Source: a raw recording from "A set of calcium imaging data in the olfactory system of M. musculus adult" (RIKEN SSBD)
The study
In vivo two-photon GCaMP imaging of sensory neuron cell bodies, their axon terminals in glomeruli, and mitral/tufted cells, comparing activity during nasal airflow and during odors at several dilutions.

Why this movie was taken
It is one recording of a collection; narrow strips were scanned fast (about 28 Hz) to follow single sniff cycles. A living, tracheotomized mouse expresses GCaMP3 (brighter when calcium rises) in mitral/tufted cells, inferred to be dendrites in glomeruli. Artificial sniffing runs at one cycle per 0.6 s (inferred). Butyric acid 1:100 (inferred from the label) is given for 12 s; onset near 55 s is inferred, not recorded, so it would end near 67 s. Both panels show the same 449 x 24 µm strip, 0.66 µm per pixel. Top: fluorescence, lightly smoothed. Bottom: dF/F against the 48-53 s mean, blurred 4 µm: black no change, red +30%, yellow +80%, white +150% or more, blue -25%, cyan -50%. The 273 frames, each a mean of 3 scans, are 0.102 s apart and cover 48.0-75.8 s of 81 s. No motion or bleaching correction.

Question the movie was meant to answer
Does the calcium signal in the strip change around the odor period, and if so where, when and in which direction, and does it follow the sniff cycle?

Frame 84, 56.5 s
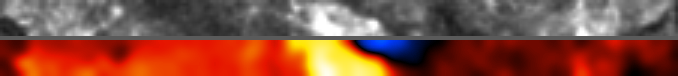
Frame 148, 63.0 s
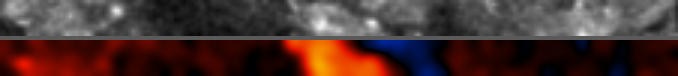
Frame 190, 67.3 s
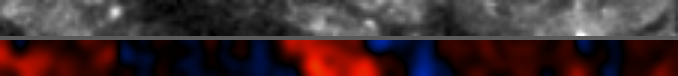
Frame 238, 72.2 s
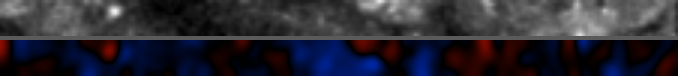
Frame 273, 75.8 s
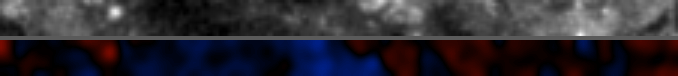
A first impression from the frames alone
Suppressed glomerular patch rebounds over many sniffs after odor, as a lasting gain increase and not a single burst. Seen: the patch sits near -15% with almost no rhythm early in odor. It overshoots from about 67.6 s, stays strongly raised in the 67.8, 68.6 and 69.4 s frames (locally about +40% or more at 69.4 s) and is still above its air level near 71.8 s, cycling every 0.6 s. The same diagonal border separates opposite-sign changes during and after odor, with the signs swapped, which points to two anatomically distinct units. Established: classical postinhibitory rebound firing usually lasts well under a second. Inference: a rebound lasting about 4 s and carried by successive sniff volleys fits better with sensory axons recovering from suppression, release from presynaptic inhibition, or slow disinhibition. The notes list the mechanisms but do not use the duration to separate them. Slow GCaMP3 decay cannot explain fresh peaks about 0.8 to 2 s after offset.

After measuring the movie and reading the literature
Silenced smell patch rebounds for seconds after odor
In all four recordings of one spot in a mouse's smell center, a small patch that an odor had dimmed for 12 seconds became brighter than before for several seconds once the odor stopped, and a stronger response to each sniff probably accounts for only part of that rise.

What caused this rebound could not be tested: there is no recording of the sensory input, no airflow trace and no varied odor duration, and all four movies show one field and one odor.

What is seen is solid. A bright patch, probably dendrites of one glomerulus or part of it, loses most of its sniff rhythm during butyric acid while the tissue across a diagonal border is strongly excited. When odor ends the patch overshoots, in 4 of 4 movies. In the main movie it reaches +41% about a second after the neighbor's last peak and decays with a time constant near 2.5 s. Trial 2 is weaker, and its mean barely fell during odor. Odor and after-odor changes are opposite across the patch in all four, and no other part of the strip rebounds comparably.

Processing did not create it. Registration leaves it standing, shifting a still image reproduces little of it in the main movie, and averaging treats both periods alike. Motion does matter elsewhere: in trial 4 it would add up to 14%. Whether the small residual at the end is real is doubtful, since the pre-odor level also wanders and focus could change.

The first reader called it a lasting gain increase. The sniff swing does rise in 4 of 4, by 15-44%, but only for about 2.4 seconds; within single trials the rise is secure in 3 of 4, and later windows are not significant. Taking the silent level from the drop during odor, stronger volleys explain 11-25% of the overshoot, with upper limits of 26-41%. I infer that most of it is a slow pedestal, at about 65%. The weak point is light from the bright neighbor: a 20% leak would hide deeper suppression and raise the gain share to 37-69%. The fitted leak is 0.6-6%. The patch rhythm is also delayed by 80-100 ms late in odor, so what remains is not just a scaled-down copy.

Duration alone does not separate mechanisms. A pedestal suits slow disinhibition, but published glutamate imaging ties such suppression to reduced input, and I leave bulbar and sensory origins at even odds.

The phenomenon is known. PMC13066794 reports inverted after-odor patterns, with rebound of suppressed glomeruli, over seconds in awake mice. What is left as new is the split between swing and pedestal under a steady rhythm near 1.67 Hz, which makes the sniff bursts described in PMC3610170 an unlikely cause. The likely source paper was not accessible.

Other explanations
1. Lasting gain increase (first reader). For: swing up in 4 of 4 in the first 2.4 s. Against: share of the rise 11-25% in 4 of 4 at zero leak; later windows not significant. As the main account about 20%, because large leak or broad volleys would rescue it.

2. Sensory axons recovering, or release from presynaptic inhibition. For: the airflow rhythm goes first; PMC8059884 finds suppressive M/T signals usually accompanied by less glutamate. Against: simple recovery gives no overshoot. Not excluded; about 30%.

3. Motion or focus drift. In-plane correction leaves the effect in 4 of 4; displacement alone predicts 0.3-1.3% after odor in the main movie, but up to +14% in trial 4, about -7% in trial 1 and +4 to +6% in trial 2. Focus change cannot be corrected and could supply the late residual. Under 5% for the early rebound.

4. Slow indicator decay. Against: the patch was below or near baseline before it rose; the neighbor decays with tau 0.34-0.48 s.

5. Light from the bright core. Wrong sign to create the rebound, but it can mask deeper suppression and may cause the 80-100 ms late-odor phase delay: the patch then still lags the core by 46-73 ms, so leak alone does not explain it.

6. Flow or valve transient at odor end: unmeasured; the whole-patch specificity argues against it; about 5%.

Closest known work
Nearest: PMC13066794 (opened, passages read). Same: mitral/tufted glomerular dendrites in mice, after-odor pattern inverted relative to odor, lasting seconds, with rebound of suppressed glomeruli named; it suggests release of bulbar inhibition. Different: awake mice, 5 s odors, GCaMP6f; no swing-versus-pedestal split seen in the passages read. Left as new here: that split, in one patch under regular sniffing.

PMC8059884 (opened, passages): suppressive M/T calcium signals nearly always accompany reduced glutamate; no offset rebound in the passages shown.

PMC3610170 (opened, passages): apparent offset responses can follow sniff bursts in awake mice; here the rhythm stays near 1.67 Hz.

PMC6397952 (opened, passages): some M/T cells signal concentration decrements within a sniff.

PMC7335155 (opened, passages): inhibitory odor responses at the sensory level.

Patterson 2013 (odor afterimage): seen only as a citation in a check, not opened.

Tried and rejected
- Motion as the source: rejected for the early rebound, not for the late residual.
- Max-minus-min swing: inflated by trends; replaced by detrended lock-in.
- Other ROIs: the tighter one has first-window swing ratio 1.07-1.48, p=0.026; the right lobe 0.99-1.35, p=0.11.
- Post-odor phase shift: direction changes with the assumed frequency (later at 1.675 Hz; mostly earlier at 1.664-1.669 Hz), so no claim is made.
- Equal rebound elsewhere in the strip: none.
- PMC4585128 for undershoot or offset: no matching text.
- Display and averaging: three-scan averaging passes 95% of the sniff rhythm and 82% of its second harmonic, equally before and after odor, so it cannot create the effect. The gray panel's gamma was inverted and its offset calibrated; no duplicate frames; patch clipping 0.1% in the main movie and 2.5% in trial 4. The 27.8 s excerpt hides the first 48 s and any return after 75.8 s. The raw recordings were not available.

